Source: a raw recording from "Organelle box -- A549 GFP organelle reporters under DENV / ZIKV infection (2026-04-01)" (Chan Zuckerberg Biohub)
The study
Live A549 human lung adenocarcinoma cells, each well carrying one GFP-tagged organelle marker, were imaged in 3D on a spinning-disk confocal, either uninfected or infected with Dengue or Zika virus. The collection allows organelles and cell shape to be compared over time between conditions.

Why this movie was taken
It is one field of an uninfected control well (A1), among 18 control fields with this marker (wells A1, A2); matching fields exist for Dengue (A3, A4) and Zika (A5, A6). Left panel: GFP-SEC61B, marking the endoplasmic reticulum, as a maximum projection that may not span the whole cell depth, shown with gamma 0.7; the brightest parts can saturate. Right panel: label-free phase of the same field, one plane. Scale 0.352 µm per pixel, each panel about 210 µm wide. There are only 4 frames, at 0, 6, 12 and 18 h after the first frame; filming began a few hours after virus was added to the infected wells. Cells can move, divide or detach unseen between frames. Bleaching, drift and focus are uncorrected. Fields of one well may overlap and are not independent replicates.

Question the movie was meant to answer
Without virus, what do the endoplasmic reticulum signal, cell shape and cell number do over 18 h, as a baseline for infected wells?

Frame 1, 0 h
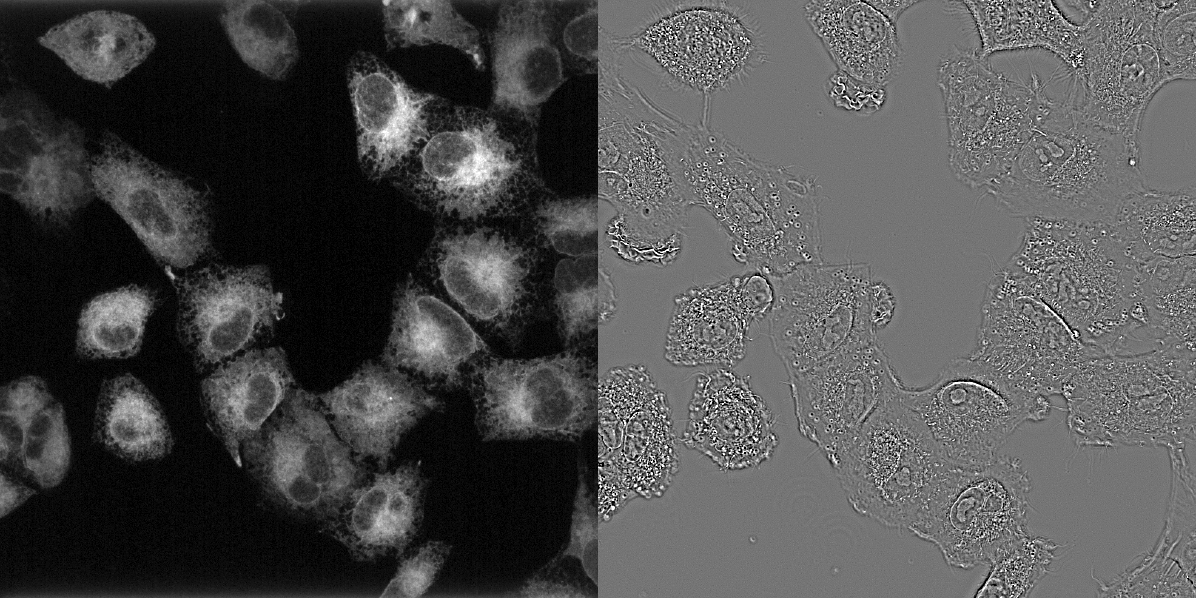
These A549 cells are an epithelial line from human lung, and each carries GFP on SEC61B, a tail-anchored subunit of the Sec61 translocon through which new secretory and membrane proteins enter the endoplasmic reticulum. Because the ER is one continuous membrane, the marker outlines the nuclear envelope, the dense sheet-rich ER beside the nucleus and the tubular network that microtubules and membrane-shaping proteins extend toward the cell edge. Dengue and Zika are known from other work to build their replication compartments from ER membrane, so this uninfected well asks how much the ER, cell shape and cell number change through ordinary growth and migration alone.

At the start, about 27 mostly flattened cells stand in chains and clusters over roughly two thirds of the substrate. SEC61B rims the nuclei, peaks in a juxtanuclear mass often on one side, and thins to a lacy periphery, so the ER is already polarised without virus. Its brightness differs between neighbours, probably from unequal expression, and partly from cell thickness. A few cells already have lobed or paired nuclear bodies, one with a small accessory body beside the main nucleus. Crumpled, mostly SEC61B-poor folds at several cell edges look like ruffling or retracting lamellae. No cell is fully rounded, but one compact, granular cell lacks a clear nuclear outline and has a bright SEC61B bar between two dark patches. Fine retraction-fibre-like strands fringe it, so it may be in or near division; an ER cap lying over a lobed nucleus could look similar, and DNA is unlabelled.

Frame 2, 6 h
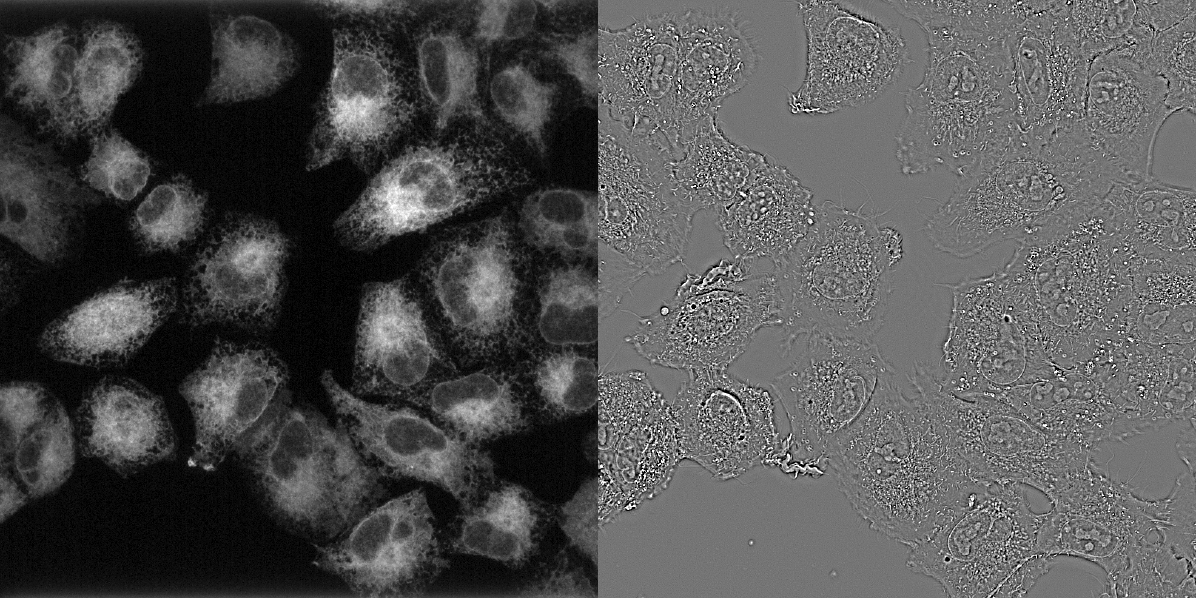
The A549 cells are spreading and migrating into open substrate while the ER is remodelled along with cell shape. The brightest cell beside the central gap, probably the same one by its intensity, has elongated. Its dense SEC61B-rich ER, formerly on the far side of the nucleus, now faces the gap, and an open tubular network extends behind. The microtubule array and nucleus have probably repositioned as the cell polarised, since microtubules organise ER in other cells; neither is labelled here. Several neighbours also have nuclei indented beside the ER mass.

About 31 cells now cover nearly four fifths of the field, up from about 27 and two thirds. Where one elongated cell lay, two small neighbours now stand, each with about half its projected area (about 550 against 1,200 µm²) and half its SEC61B signal. That fits an unseen division sharing the ER between daughters. A second, larger pair occupies the place of the compact cell that lacked a nuclear outline at 0 h; these too may be daughters, but migration could also bring them together. Crumpled folds persist at some cell edges, one with SEC61B-positive spots, as expected for retracting or ruffling membrane that still holds a little ER. The reticular ER persists without widespread collapse or rounding, so polarity shifts alone would not indicate infection.

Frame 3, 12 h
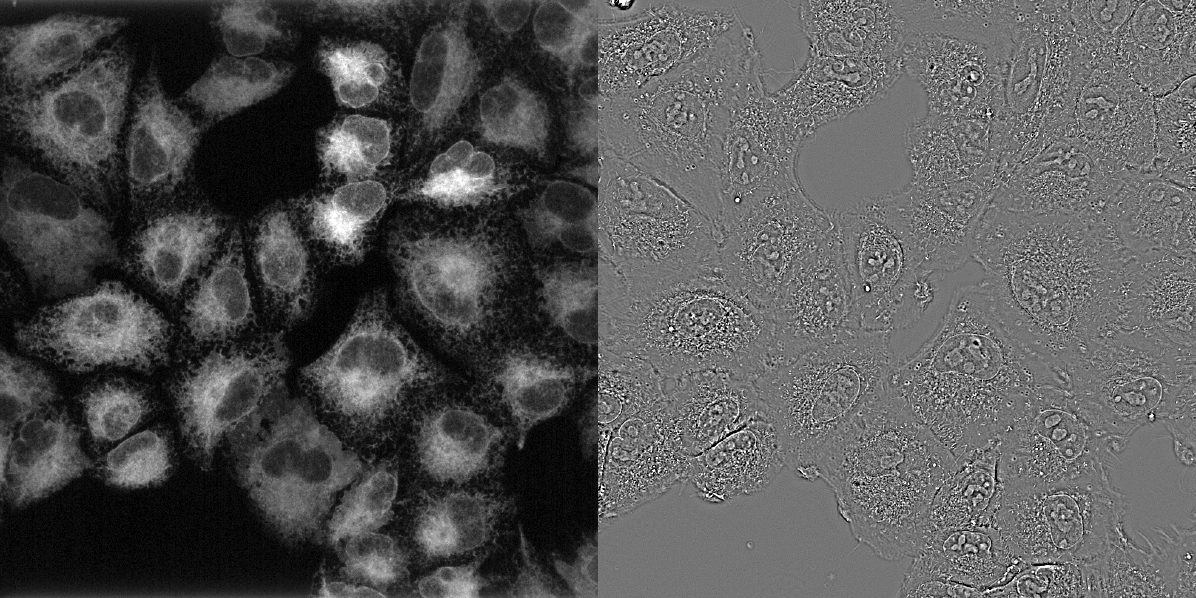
The A549 population is proliferating and closing its gaps. Roughly 40 cells now occupy the field, up from about 31, and they cover close to nine tenths of it, although migration across the edges contributes. Two SEC61B-bright cells stood beside the central gap at 6 h, and four compact ones of similar brightness lie there now, each with about half the projected area (near 800 against 1,500 µm²) and roughly 60% of the projected signal. The likeliest reading is two unseen divisions, with daughters inheriting ER and marker. A tightly apposed pair of small cells at the lower left, where one cell sat, fits the same pattern.

In the bright four, ER is packed into a dense cap beside the nucleus, and two nuclei are lobed or in several bodies. Crowding around the centrosome, or imperfect nuclear reassembly after mitosis, could explain this, though a few nuclei in this field were lobed from the start. Signal per area rises only slightly, so the caps mean denser packing and need not mean more ER.

Spreading neighbours have linked up, enclosing the former channel as a smaller hole. Most of the earlier edge folds are gone, probably spread or retracted, and a few small ones remain. Thus compact ER caps and lobed nuclei can arise without virus.

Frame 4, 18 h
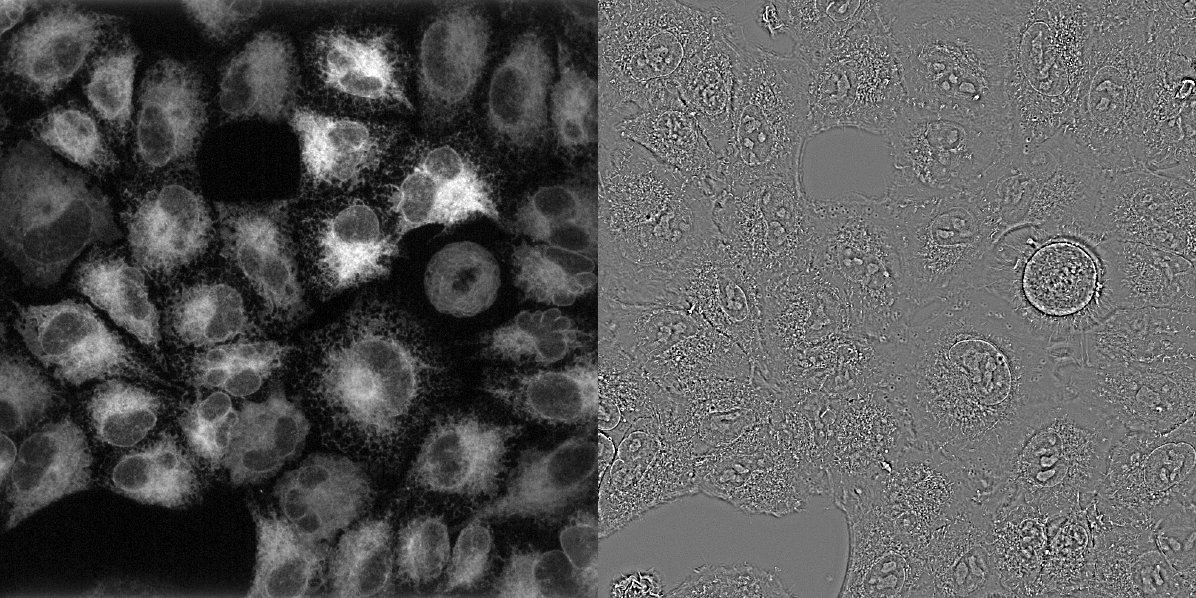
The uninfected A549 population is still dividing, and now one cell is caught in mitosis. It has rounded up to about 26 µm, leaving retraction-fibre-like strands on the substrate, and by position is probably the large, flat cell present there at 12 h. SEC61B no longer outlines a nucleus. The ER wraps the cell in concentric layers around a dark centre, where chromosomes and spindle probably exclude it; in other mitotic cells the spindle occupies a membrane-free zone with ER and nuclear-envelope membrane packed outside (PMC9066052). This looks like prometaphase or metaphase, but DNA is unlabelled.

Three other large cells have each been replaced by two, the pair sharing about half the projected area and SEC61B signal apiece, so three more divisions probably went unseen. In two of these pairs the presumed daughters have strikingly lobed or multiple nuclear bodies, each rimmed by SEC61B. One of those pairs replaces a cell with a single smooth oval nucleus, so chromosome missegregation or faulty nuclear reassembly is a likely cause there.

Roughly 44 cells now cover about 94% of the field, with migration again contributing. Spreading cells have halved the central hole and sealed the lower channel. The bright four have spread by roughly a third and their tubular networks have opened, yet their caps persist, so crowding alone does not explain the caps. Rounding with ER reorganisation and fragmented nuclei therefore belong to the baseline.

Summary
In these uninfected A549 cells, SEC61B marks one continuous ER: nuclear envelope, dense juxtanuclear ER and a peripheral tubular network. At 0 h, about 27 mostly flat cells covered two thirds of the field, their ER often already polarised and a few nuclei already lobed. By 6 h, about 31 cells were present, one cell had been replaced by two half-sized ones, and a bright cell had elongated with its dense ER facing the gap, so ER layout probably follows cell polarity. By 12 h, about 40 cells had linked across much of the open space. Four compact bright cells lay where two had been, each with about half the area, probably after two unseen divisions, with daughters inheriting ER and marker. By 18 h, about 44 cells covered about 94% of the field. The bright four had spread again and reopened their tubular networks but kept dense caps. Three more cells had probably divided, two of them into daughters with lobed or multiple nuclear bodies. One cell was round, about 26 µm across, with layered ER around a dark centre and no nuclear outline, consistent with mitosis. Cell spreading had sealed the lower channel and halved the central hole.

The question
This movie answers partly. Across all four frames, cell number rises about 1.6-fold, but these are estimates that include partial cells and migration across the edges. Cells change from separated groups to a nearly closed sheet, and shape varies with spreading, crowding and mitotic rounding (18 h). The ER stays reticular in interphase cells. Field-wide SEC61B signal rises about 1.5-fold, in step with cell number and cover, while signal per cell-covered area changes by only about 10%. Total ER cannot be judged, because projection depth, cell thickness, saturation and bleaching affect intensity. Compact caps (12 and 18 h), lobed nuclei (all frames, most striking at 18 h) and rounding belong to the baseline. Three other control fields, from both wells, also fill in and show lobed nuclei, and one has two rounded cells with layered ER at 12 h. Their frequency still needs counting across all control fields.

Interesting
1. Lobed or multiple nuclear bodies appear in a few cells from 0 h and in more at 18 h, including two presumed daughter pairs. They could reflect faulty nuclear reassembly, missegregated chromosomes (ER-wrapped chromosomes outside the spindle zone favour micronuclei in other cells, PMC9066052), indentation by organelles, or stress from light or marker expression. The shapes are clear; the cause is uncertain. A DNA label, rapid imaging through mitosis, and unimaged and unlabelled controls would separate these.

2. Bright cells keep dense ER caps after spreading (12 to 18 h). High GFP-SEC61B might promote ER clustering, or the caps may follow the centrosome and Golgi. In other cells, excess untagged or HA-tagged Sec61β bundled ER with microtubules, whereas a form with RFP at its N-terminus did not (PMC6019657). Persistence is fairly clear, an expression effect is speculative. Endogenous tagging, centrosome and Golgi markers, and electron microscopy could test it.

3. The rounded cell's ER lies in concentric layers (18 h), suggesting mitotic sheets or cisternae excluded from the spindle region. Mitosis is very likely; sheet structure is uncertain in a projection. Three-dimensional super-resolution with DNA and tubulin labels would show it, and whether daughters inherit ER equally.

